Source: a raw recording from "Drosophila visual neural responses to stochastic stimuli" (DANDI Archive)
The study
The authors alter ion channel expression in single cell types of the fly's motion-detection circuit and ask how the timing of excitatory and inhibitory inputs relates to the speed tuning of motion detection. Mi1 is an excitatory medulla input to the direction-selective T4 cells.

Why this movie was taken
It is one of many recordings collected to measure visual responses of individual neuron types with altered channels; it was not chosen for what it shows and may be uneventful. A living female Drosophila melanogaster overexpressing the potassium channel slowpoke in Mi1 is imaged in the optic lobe by two-photon microscopy (930 nm). Mi1 neurons carry GCaMP6f, brighter when calcium rises. One fluorescence panel. Visual stimuli were used in the session, but what was shown during this clip is not stored. The clip is an excerpt (raw frames 2529-3308 of 10105), 4 raw frames averaged per movie frame, about 0.31 s apart, 0 to 59.69 s if the stated 13 Hz is right (a series header says 3 Hz). Averaging hides faster changes. Frames appear already motion-corrected, so black margins and jumps can occur; stripes or uniform flicker are probably stray stimulus light. Contrast is fixed, with 1 px smoothing; scale not recorded; the picture may be rotated or mirrored.

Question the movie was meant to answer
Does calcium in these Mi1 neurons change during the session, and if so where and with what time course?

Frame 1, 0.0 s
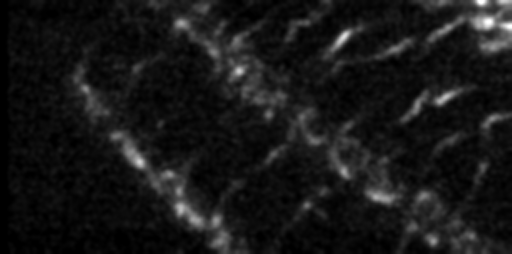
Mi1 neurons are columnar cells of the fly's medulla, roughly one per visual column. Each sends a neurite inward from a soma at the medulla's outer edge and, from other work, arborises in layers M1, M5 and M9–10. Their main lamina input, L1, is inhibitory and is itself quieted by light, so brightening releases Mi1 from inhibition and depolarises it, while dimming hyperpolarises it and lowers its calcium (PMC6079023). Calcium entry supports release of acetylcholine onto T4 dendrites in M10.

Here the cells carry extra slowpoke, a BK channel opened by calcium and depolarisation. More of it should repolarise Mi1 sooner, possibly making its signal smaller or briefer and shifting the timing of excitation onto T4. GCaMP6f reports calcium, which only follows voltage slowly.

The section cuts two roughly parallel arbor layers, one a string of varicosities and the other made of loop-like clusters, probably neighbouring columns. Thin neurites cross between them, and thicker ones run toward a very bright group at the field's corner. The layers are probably two of the three Mi1 arbors, but I cannot assign them from this frame.

GCaMP signal differs between cells and segments, yet resting calcium, expression and how much of each process lies in the plane all contribute. This frame is therefore a starting level, not evidence of a response or of rest.

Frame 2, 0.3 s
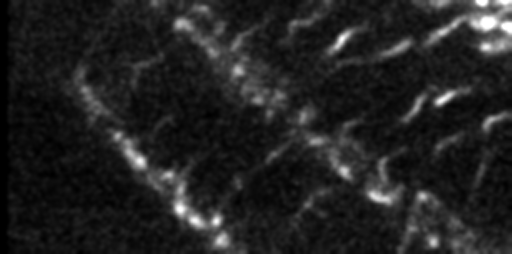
The Mi1 cells brighten across most compartments over this third of a second, which is too brief a change to call a calcium response. The varicose layer, both ends of the loop-like layer, the thick neurites and the very bright group all gain roughly a fifth to a half. GCaMP6f can rise within 0.3 s, so a shared calcium entry is possible. The tissue between them also brightens, probably from stray light, but by much less than the processes gain.

The section has probably shifted slightly in depth as well. In the inner of the field's two arbor layers, nearest the thick neurites, one cluster loses its ring-like outline while a curved neurite appears beside the next. Fine branches also appear between the layers. Neurites cannot grow or withdraw this fast, and a calcium rise alone would not redraw their shape. The loops noted earlier depend on the plane, so they are weak evidence for separate columns.

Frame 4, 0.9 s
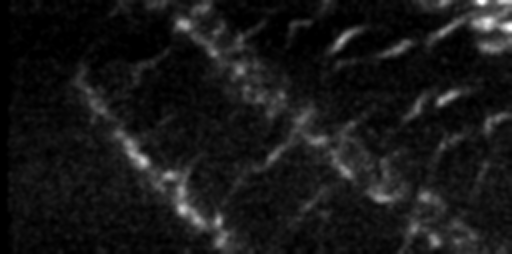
The Mi1 processes lose GCaMP signal over this interval, but a calcium fall cannot be separated from movement through the focal plane. The thick neurites stay bright at first, then several dim together in the last third of a second while largely keeping their courses. The varicose layer had already begun dimming. GCaMP6f can decay this quickly, so calcium clearance by pumps and exchangers after a small rise is possible, and extra slowpoke could shorten calcium entry by speeding repolarisation. Nothing here tests that.

Against a single shared calcium decline, one neurite crossing between the arbor layers becomes brighter and more continuous, while the curved neurite noted earlier fades. Different stretches of Mi1 are therefore probably coming in and out of focus. The brightening I noted in a thick neurite did not last, so it gives no evidence of a sustained response.

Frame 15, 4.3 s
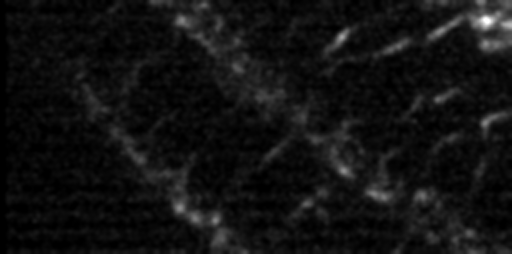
The Mi1 arbors lose GCaMP signal in step with a change in the stray light, the first sign that a stimulus may be acting. Fine horizontal stripes, probably stimulus light, appear from about 2.2 s. The varicose layer is already falling by 2.5 s, has lost more than half of its signal by 3.4 s, and falls least at its end with the persistent bright varicosities. Such a drop suits calcium entry through presynaptic channels ceasing as Mi1 repolarises, with pumps clearing the rest.

The compartments do not fall together. The short thick neurites nearest the arbors dim over the same second or two, whereas one longer-lasting thick neurite and the very bright group stay high until about 3.1–3.7 s and fall only by 4.3 s. Slower clearance or longer input there could explain the delay.

The hooked neurite at the field's edge weakens and then brightens again at 4.3 s, and clusters in the inner layer change outline, so depth movement probably adds to some of these differences. One fall cannot show whether the stripes caused it.

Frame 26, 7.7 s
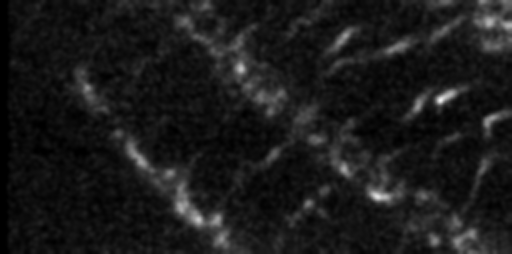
The Mi1 cells stay at a low GCaMP signal while the stripes last, then begin to rise once they vanish. The stripes are present until about 7.1 s and gone by 7.4 s, and by 7.7 s the varicose layer and the short thick neurites have brightened clearly. The order, stripes first and arbors next for both the loss and the gain, suggests that a change of stimulus sets Mi1's calcium entry. The processes brighten more than the tissue between them, so added stray light does not explain the gain.

Within the low phase, the arbors and most thick neurites dim by 4.9 s, brighten at 5.5 s and dim again at 6.2 s. Calcium could follow brief shared input at this pace, but whole-brain movement in depth could also produce a common flicker this quick.

At 7.7 s the recovery is uneven. The brightest short thick neurite, its neighbour and the hooked neurite reach their highest level of the interval, while the very bright group remains below its 4.3 s level. The varicose layer also changes outline, so shifting focus probably contributes.

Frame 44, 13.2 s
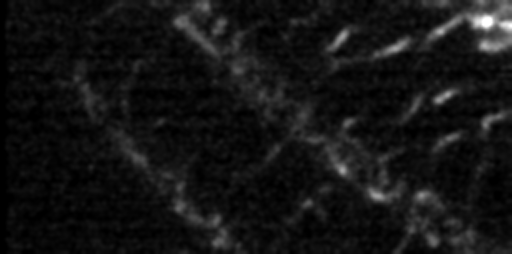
The Mi1 arbors hold a raised GCaMP signal for about four seconds, then lose half of it almost at once, just after stripes return. The varicose layer brightens by 8.6 s and is still high at 12.0 s. Stripes appear between 12.0 and 12.3 s, the layer drops by half between 12.3 and 12.6 s, and it is dim along its whole length by 13.2 s. It keeps its course and its varicosities in place, as expected if calcium influx through presynaptic channels stopped and GCaMP6f followed. The same order was seen about 10 s earlier, so a stimulus-driven fall in Mi1 calcium is now the leading explanation.

The fall again spreads unevenly. By 13.2 s the varicose layer has lost about three fifths of its signal and the inner layer's middle about half, the short thick neurites a third to a half, and the very bright group, which had strengthened from about 9.5 s, rather little. Arbors may clear calcium faster than neurites or lose their input sooner.

At one end of the inner layer a straight process stands out as a bright varicosity fades, so depth movement may add a little.

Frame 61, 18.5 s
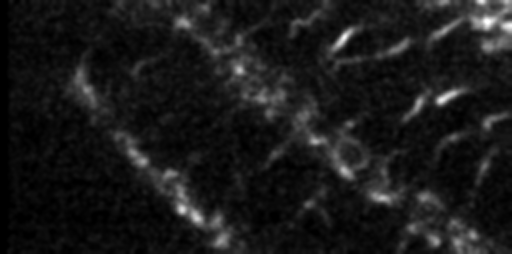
The Mi1 cells stay at a low GCaMP signal for about four seconds, while the stripes last, then brighten in both arbor layers and many thick neurites once the stripes vanish at about 17.2 s. This is the second rise to follow the loss of stripes, about 10 s after the first, so a shared, stimulus-driven depolarisation is the likely cause. The very bright group and several thick neurites decline gradually through the low phase, to their lowest at about 16.6–17.8 s; other compartments thus fell too, but later than the arbors.

The varicose layer recovers first, already brighter at 17.5 s, while the short thick neurites and the bright group rise mainly by 18.5 s. Synaptic depolarisation opening calcium channels in the arbors could produce this order, with neurites following through weaker influx or slower spread; that is a guess.

The processes mostly keep their courses, and the tissue between them hardly brightens, so stray light fits poorly. A ring in the inner layer sharpens and a fine branch appears near one end of that layer, so refocusing may contribute.

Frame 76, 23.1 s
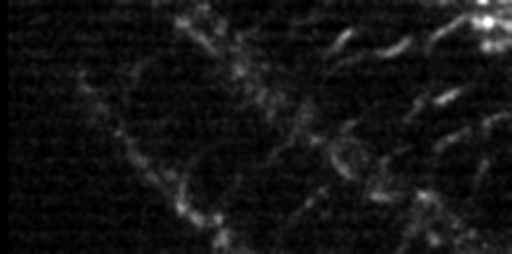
The Mi1 arbors keep a raised GCaMP signal until 22.2 s, then lose about two thirds of it by 23.1 s, a third fall about 10 s after the last. The varicose layer is near its brightest at 20.9–21.2 s. Stripes return at 22.2 s while it is still high, and it falls from the next frame on, most at its far end; the inner layer weakens too. This repeats the order of the falls near 2.5 and 12.5 s closely enough to make a stimulus-driven drop in arbor calcium entry, followed by clearance, the best explanation.

The short thick neurites and the very bright group behave differently. They flare at 22.5 s to their highest level of the interval, just as the varicose layer declines, and then dim, the bright group remaining fairly strong at 23.1 s. A last burst of input as the stimulus changes could do this, but a brief shift into focus could as well.

At one end of the inner layer a straight process again stands out where a bright varicosity fades. Movement could recur with the stimulus, though the dimmed varicosities mostly stay in place.

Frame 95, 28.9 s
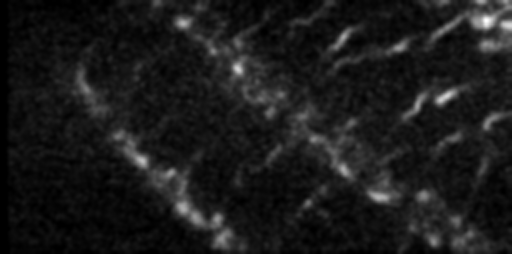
The Mi1 cells stay low for about four seconds while the stripes last, then regain GCaMP signal abruptly between 27.4 and 28.0 s, in the varicose layer, several thick neurites and the very bright group. That group and several thick neurites had declined later than the arbors, as in the earlier low phases. The stripes vanish at 27.4 s, just before the rise, for the third time. Shared depolarisation opening calcium channels would explain the sharp, widespread gain, and the signal is largely maintained at 28.9 s.

Rises after about 7.4, 17.2 and 27.4 s, and falls after about 2.2, 12.2 and 22.2 s, give a cycle of 10 s with roughly equal halves. So regular an alternation, tied to the stray light each time, points to a repeating stimulus rather than spontaneous activity.

The arbors do not clearly lead this time, weakening my guess that calcium rises there before the neurites. The varicose layer's far end strengthens only by 28.9 s, and the inner layer's ring appears then blurs, so focus probably still contributes.

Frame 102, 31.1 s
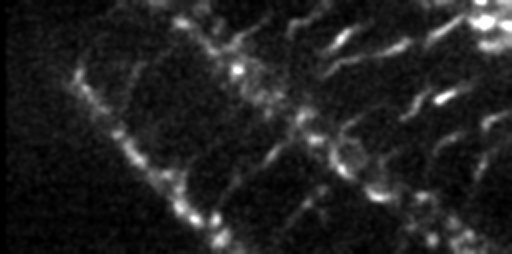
The Mi1 cells stay in their high-GCaMP phase, and by 31.1 s both arbor layers, several thick neurites and the very bright group are brighter than at 28.9 s. The rise is not steady: thick-neurite signal sags around 29.8–30.2 s, then recovers over the next second. The varicose layer's far end strengthens from 30.5 s onward. Continued or renewed depolarisation could keep calcium entry ahead of clearance. If so, the extra slowpoke has not prevented a signal lasting about three seconds, although without control cells its effect on size or timing cannot be judged.

The brightest short thick neurite reaches its peak for this interval at 31.1 s, while its immediate neighbour dips at 30.8 s and recovers almost fully. So brief a difference need not mean different input to neighbouring cells. The stray light also jumps from frame to frame now that the stripes are absent, and crossing neurites become more continuous and the inner layer's ring clearer. A fluctuating stimulus and small shifts of focus could both make the high phase uneven.

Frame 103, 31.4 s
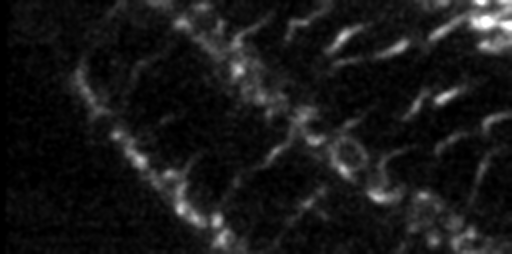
The Mi1 cells dim over this third of a second, too briefly and unevenly to count as a calcium fall. The varicose layer loses about a third at its far end and a fifth elsewhere, and the brightest short thick neurite loses nearly a third, while the very bright group hardly changes. GCaMP6f can begin to decay this fast if calcium entry drops, so a short dip in input is possible.

The background between the processes also falls by about half, probably because stray stimulus light dropped. That cannot account for the whole loss in the arbors, but a darker background makes thin processes look sharper. In the inner layer, the partial ring becomes a nearly complete loop, a crossing neurite joins the layer as a continuous process, and fine branches show beside the loop and beyond the varicose layer. A slight shift in depth probably helps to redraw these outlines.

The greater clarity at 31.1 s was therefore weak support for the idea that better focus raised the signal then.

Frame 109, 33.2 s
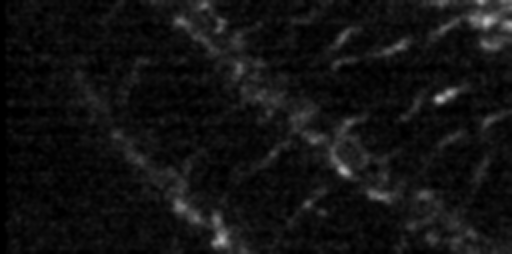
The Mi1 cells now lose GCaMP signal for a fourth time, again about 10 s after the last fall and again as stripes return, which strengthens the case for a repeating drive. The varicose layer first rebounds at 31.7–32.0 s, so the dimming at 31.4 s was only a brief dip. It then fades step by step from 32.3 to 33.2 s, by about 70% along much of its length and least at the end with the persistent varicosities. The inner layer and many thick neurites fall too, and the very bright group weakens mainly from 32.6 s.

A decline over roughly a second fits calcium entry dropping as Mi1 repolarises, with pumps and GCaMP6f's own decay setting the pace. The stripes appear at 32.3 s, with the first step of the fall. The brightest short thick neurite loses less than the arbors and flickers, as if its calcium cleared differently or its place in the plane varied. A straight process at one end of the inner layer stands out once more, so a small depth shift may contribute.

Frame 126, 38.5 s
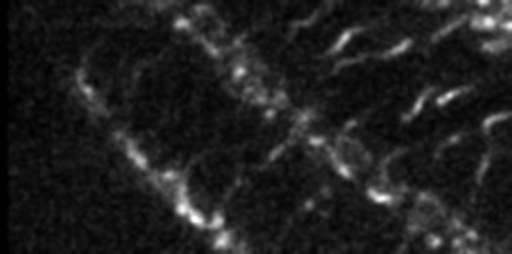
The Mi1 cells regain GCaMP signal for a fourth time, rising from 37.2 to 38.5 s, about 10 s after the previous rise. That regularity fits a repeating stimulus depolarising Mi1 and opening its calcium channels. The low phase before it is uneven: the varicose layer is weakest at 33.5–33.8 s and partly recovers at 34.2–35.4 s, while the inner layer's middle and several thick neurites are weak again at 35.7–36.6 s. Stripes are clear at 35.7 s and gone by 37.2 s, just before the rise, as they were before each earlier one.

The varicose layer is already brighter at 37.5 s and more than doubled by 38.2 s, while the brightest short thick neurite's neighbour and the very bright group rise mainly from 38.5 s. This partly revives my guess that arbors lead. Varicosities brighten largely in place, as calcium entry would produce. Rings at both ends of the inner layer sharpen and a curved neurite emerges nearby, so refocusing may add to the gain, but it would have to recur with the stimulus to explain the cycle.

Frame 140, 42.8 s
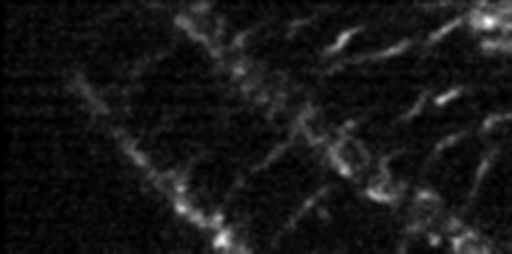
The Mi1 cells hold their high-GCaMP phase for about four seconds, then lose signal for a fifth time, again about 10 s after the last fall and again as stripes return at 42.2 s. This further supports a repeating drive, as if calcium entry drops while clearance continues. The varicose layer goes first: it is weaker by 42.2 s, and the inner layer's middle by 42.5 s, when most thick neurites and the very bright group are still strong. By 42.8 s these dim too, though the brightest short thick neurite keeps much of its signal. Arbors may have more calcium channels and faster clearance, but that is a guess.

Thick neurites and the bright group also sag at about 40.3–40.6 s and recover by 41.2 s, while the varicose layer stays bright. A similar sag came at 30.2 s, and both fall within a stripe-free phase, when the stray light fluctuates, so brief swings in the stimulus could cause them. The inner layer's ring blurs with this sag, so small depth shifts may contribute.

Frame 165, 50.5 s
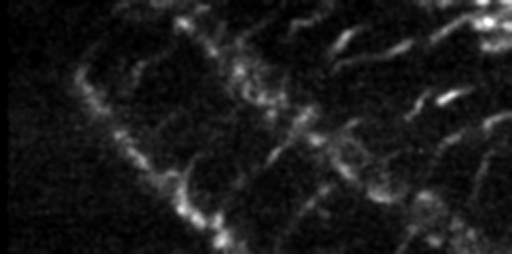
The Mi1 cells finish their low phase and regain GCaMP signal for a fifth time, about 10 s after the previous rise. The stripes that mark the low phase are gone by 47.4 s. The thick neurites and the very bright group are already brighter then, while the varicose layer rises mainly from 47.7 to 48.6 s; all remain high at 50.5 s. The neurites thus lead this time, which weakens the arbor lead I revived at 38.5 s. The processes gain far more than the tissue between them, so calcium entry during shared depolarisation remains a good explanation.

The stripes bring no clear rise in average stray light, whereas the stripe-free phases bring jumps in it from frame to frame. The two phases are therefore probably two patterns of stimulation, one steadier and one more fluctuating, rather than light and dark. Repeated brightening in the fluctuating one could keep Mi1 calcium high; that is a guess.

A steep thin neurite near the field's edge runs the other way, strongest at about 44.9 s and faint by 48.6 s, and a curved branch shows beside the varicose layer at 50.5 s. Depth shifts probably explain these.

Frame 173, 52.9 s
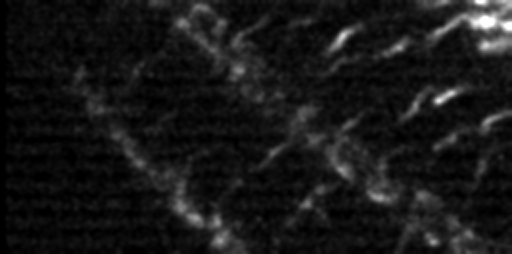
The Mi1 arbors hold their raised GCaMP signal through 52.0 s, then lose nearly half of it by 52.6 s and more by 52.9 s, a sixth fall about 10 s after the last. The arbors again go first: the varicose layer dims along its length and the inner layer also weakens, while the very bright group and most short thick neurites remain strong.

The fall looks like calcium rather than displacement. Between 52.0 and 52.6 s the varicosities, their small hook and the curved branch largely keep their arrangement as they dim, as expected if calcium entry dropped and pumps cleared the rest. Stripes return at 52.3 s with the first step of the loss, as they have each time. The average background hardly changes, so stray light cannot cause it.

Depth movement may contribute by 52.9 s, when a loop stands out at one end of the inner layer. The curved branch also fades at 51.4 s and returns by 52.0 s, so its emergence at 50.5 s probably reflected brief jitter rather than the 10 s cycle.

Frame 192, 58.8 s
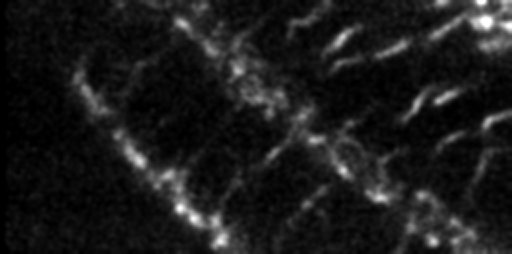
The Mi1 cells finish another low phase and regain GCaMP signal for a sixth time, again about 10 s after the previous rise. The stripes vanish at about 57.2 s, just before it. Six rises and six falls, each following the same change in stray light within about a second, make a stimulus-driven calcium cycle far more likely than spontaneous activity. The low phase is uneven: thick neurites and some varicosities partly recover at 56.0 s, then sink again by 56.9 s, much as they did at 34–36 s.

Several thick neurites, the very bright group and the inner layer's clusters brighten by 57.8 s, whereas most of the varicose layer rises only at 58.5–58.8 s. This order argues against arbors consistently leading, so the lead I proposed at 18.5 s was probably not a property of the cells.

The surrounding tissue is darker than at 57.8 s while the varicosities brighten, so stray light cannot explain their gain, while renewed calcium entry could. Crossing neurites and fine branches also sharpen by 58.8 s, so better focus may add to it, and the calcium share of each change remains unmeasured.

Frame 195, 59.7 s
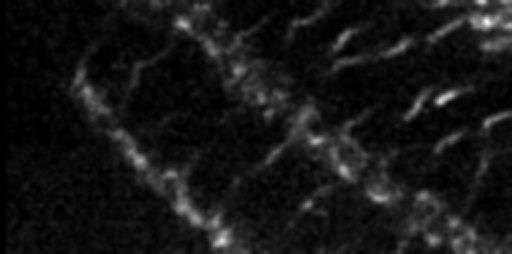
The Mi1 cells lose part of their GCaMP signal within a second of the sixth rise, about three seconds before the next fall would be due and without any return of stripes. The varicose layer dims stepwise from 59.1 s, by about a quarter, but most at its usually persistent varicosities rather than its far end, unlike the earlier falls. The inner layer's middle and the very bright group lose about a third, mainly in the last frame, and one short thick neurite more, while the brightest short thick neurite stays strong.

Dips of this size also interrupted earlier high phases, at 21.5, 31.4 and 40.6 s, while the stray light was fluctuating. A brief drop in input with calcium clearance is therefore possible. Depth movement probably contributes too: neighbouring varicosities soften into a small loop and a crossing neurite sharpens as the arbor dims.

The clip ends with a 10 s cycle that follows the stray light at every turn, so calcium most probably follows the stimulus. What the stimulus was, how much of each change is movement, and what extra slowpoke alters remain unknown.

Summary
Mi1 neurons relay lamina input, mainly from L1, through medulla columns to T4. L1 inhibits Mi1 and is quieted by light, so brightening depolarises Mi1 (PMC6079023) and calcium entry supports acetylcholine release. Extra slowpoke should speed repolarisation. Here two Mi1 arbor layers and their thick neurites carry GCaMP6f signal throughout. The signal follows a cycle of 10 s from the start of the clip to its end, locked to fine stripes in the stray light. Stripes come on at about 2.2, 12.2, 22.2, 32.3, 42.2 and 52.3 s, and each time the varicose layer falls within about half a second. They vanish at about 7.4, 17.2, 27.4, 37.2, 47.4 and 57.2 s, and each time signal begins to rise within about a second. Each half lasts about five seconds. Arbors usually fall before the thick neurites and bright group, but they do not consistently rise first. Brief dips interrupt the high phases, the last at 59.7 s, and small depth shifts redraw fine branches from frame to frame. There is no steady decline from bleaching.

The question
Yes, most probably. GCaMP signal in Mi1 changes repeatedly, in both arbor layers, in many thick neurites and in the very bright group. It is largest in the middle of the varicose layer, about 2.5 times higher in the high phase than in the low one, and smaller in its persistent varicosities, the brightest short thick neurite and the inner layer's ringed part. Varicosities dim largely in place at 12.3–12.6 and 52.0–52.6 s, and averages of the high and low phases show the same processes in the same positions. Average stray light hardly differs between phases, so it cannot explain the cycle. Another recording from the same fly shows the same cycle even more clearly. Movement tied to the stimulus could still alter the sizes, since no calcium-independent marker was imaged. The stripes show when the stimulus changed, but not what it was, and without flies carrying unaltered channels slowpoke's effect cannot be tested.

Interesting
1. After the stripes appear, arbors fall by half within about a second, while the bright group takes two seconds or more in several cycles. Calcium may clear faster, or its entry may stop sooner, at presynaptic sites. Confidence is low, because the bright group does not lag clearly in the other recording from this fly. Fast volumetric imaging with a calcium-independent red marker would test it.

2. Mi1 signal is high when stripes are absent and low when they are present. Stray light has a similar average in both phases but varies from frame to frame nearly three times more without stripes. The stripe-free phase may therefore be a fluctuating stimulus and the other a steadier one. In other work, Mi1 calcium rises transiently at light onset and then settles to a lower plateau (PMC13211874), so repeated brightening could keep it high. The association is firm, the cause a guess. The same alternation of stray light is present in five other recordings, including two from flies with altered Shaker channels. The calcium cycle is strong in one of those two, so it does not require extra slowpoke. Logged stimuli would settle it.

3. The varicose layer's middle and far end change most, while varicosities at the other end change least. Columns there could see a different part of the stimulus, or differ in expression. Confidence is moderate that the difference is real, since it repeats in most cycles, and low about its cause. Receptive-field mapping with the red marker would test it.

